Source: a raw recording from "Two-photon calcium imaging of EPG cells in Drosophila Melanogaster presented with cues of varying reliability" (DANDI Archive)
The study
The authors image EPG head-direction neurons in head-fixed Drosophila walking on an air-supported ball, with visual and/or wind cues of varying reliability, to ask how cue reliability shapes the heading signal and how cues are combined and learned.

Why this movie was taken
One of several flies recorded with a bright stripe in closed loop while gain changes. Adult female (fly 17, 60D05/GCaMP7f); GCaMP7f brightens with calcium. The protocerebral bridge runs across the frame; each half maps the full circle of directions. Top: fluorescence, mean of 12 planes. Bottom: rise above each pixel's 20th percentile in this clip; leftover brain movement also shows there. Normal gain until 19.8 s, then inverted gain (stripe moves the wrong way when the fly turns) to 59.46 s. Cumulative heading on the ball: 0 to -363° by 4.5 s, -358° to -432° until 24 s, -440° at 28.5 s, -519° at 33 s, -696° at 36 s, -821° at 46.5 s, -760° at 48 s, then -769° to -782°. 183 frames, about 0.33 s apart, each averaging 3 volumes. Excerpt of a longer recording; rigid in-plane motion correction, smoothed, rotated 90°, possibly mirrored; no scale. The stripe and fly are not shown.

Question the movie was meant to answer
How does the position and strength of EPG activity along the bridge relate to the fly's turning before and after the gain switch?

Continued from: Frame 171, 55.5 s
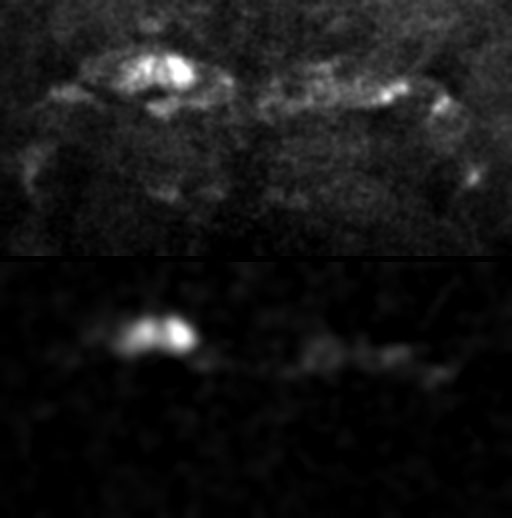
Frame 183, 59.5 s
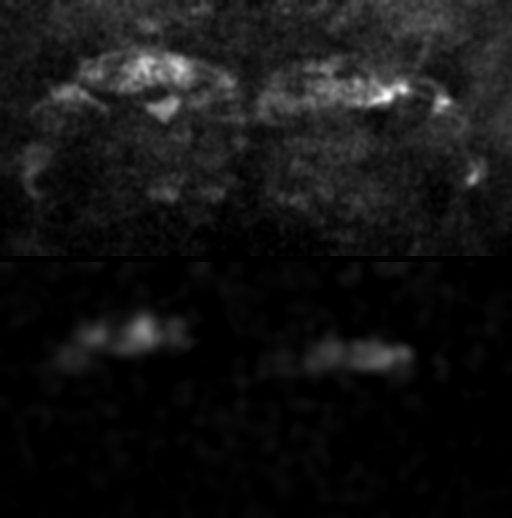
The compass bump loses its sharp peak within about 1.3 s and ends weak and broad, so the flare at 55.5 s was brief. At 56.2 s focus returns and the second half's copy and the outward flank reappear, so their absence was mostly optical; the first half's peak has already begun to fall. By 56.8 s, EPG calcium in the first half drains from the inner midway glomerulus and spreads outward, while the second half's copy brightens. Activity swings partly back at 57.5 s, then dims in both halves, peaking about one glomerulus against the opening-lap direction.

Heading changes by only about 6° after 55.5 s, so neither PEN integration nor the inverted stripe readily explains this. Low walking drive probably weakens recurrent excitation, letting the bump spread and drift; forward walking isn't given. The bridge stays sharp at the end, making defocus an unlikely cause of the final dimming.

Overall, the bump follows turning closely before the switch. From 24 to 46.5 s it follows turning just as closely with the sign reversed, as the inverted stripe predicts; afterwards the coupling loosens. Strong peaks recur under inverted gain and fading occurs with little turning, so strength does not simply report cue conflict.

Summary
EPG neurons hold the fly's heading as one bump of activity, copied in both halves of the bridge. From other work, recurrent excitation and broad inhibition, partly from Delta7 neurons, confine it, PEN neurons push it during turns, and ring neurons tie it to visual cues. GCaMP7f shows the two copies shifting together and crossing the ends of the map together. In the opening 363° turn the bump made about one lap and stopped near its start by 4.9 s. It then held, with swings of about two glomeruli at 9–15 s that matched turns of 46–67°, and passed 19.8 s without a jump while the fly stood at one heading. From 24 to 46.5 s the fly again turned in the negative direction, by 410°, and the bump ran backwards by a little over one lap, sweeping across the ends of the map at 34.6–36.6 s. At 46.5–48 s a positive turn widened the bump and moved it about one glomerulus further the same way. From 48.7 s, with heading almost constant, the bump faded, drifted, flared briefly at 55.5 s and ended weak and broad.

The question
Largely answered for position in this fly. Before the switch, bump position follows turning almost one-to-one (slope −0.97 in the opening-lap convention), but the cues agree, so their roles cannot be separated. Under inverted gain, from 24 to 46.5 s, the size of the relation is unchanged but its sign flips (slope +0.95), which is what the stripe predicts and PEN drive opposes (28.1, 35.0, 36.6 and 45.1 s). The flip is there from the first turn after the switch. A model that relearns path integration with reversed gain needs about 20 hours to do so (PMC9286743), so direct visual control is likelier than rewired self-motion. The turn at 46.5–48 s is an exception, and coupling is lost once turning stops. Strength follows turning speed better than gain: it is highest in the fast turns at 3.9 and 34.3 s and low when the fly stops (22.5, 51–59 s), with a rank correlation of about 0.6. Other recordings warn against generalising: by rough tracing, fly 19 also has opposite signs under the two gains, whereas fly 28 keeps its normal sign under inverted gain. Coarse heading and no stripe position limit the answer.

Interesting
First, after 46.5 s the reversed coupling loosens. Activity appears briefly on both flanks at 47.7 s, and the bump later drifts by one to two glomeruli without turning. Competing PEN and visual inputs may explain the first and low walking drive the second; I am moderately sure of the movements, unsure of the causes. Aligning bump width with turning and forward speed, in darkness and with a fixed stripe, would test this.

Second, the balance between the two copies varies: about four to one at 22.5 s, near equal at 28.1 s, and reversed at 13.4 s. Uneven labelling or depth is likely, but the change from 22.5 to 28.1 s comes with a shift of only about one glomerulus, so a real asymmetry is possible. A calcium-independent marker co-expressed in EPG neurons, with plane-by-plane measurement, would separate these.

Third, a thin process entering the bridge brightens when glomeruli near the midline are active, around 13.4 and 38.6 s. It may be an EPG cell-body fibre carrying calcium along with its glomerulus; I have low confidence, since focus shifts could mimic this. Sparse labelling of single EPG neurons, imaging fibre and glomerulus together, would test it.

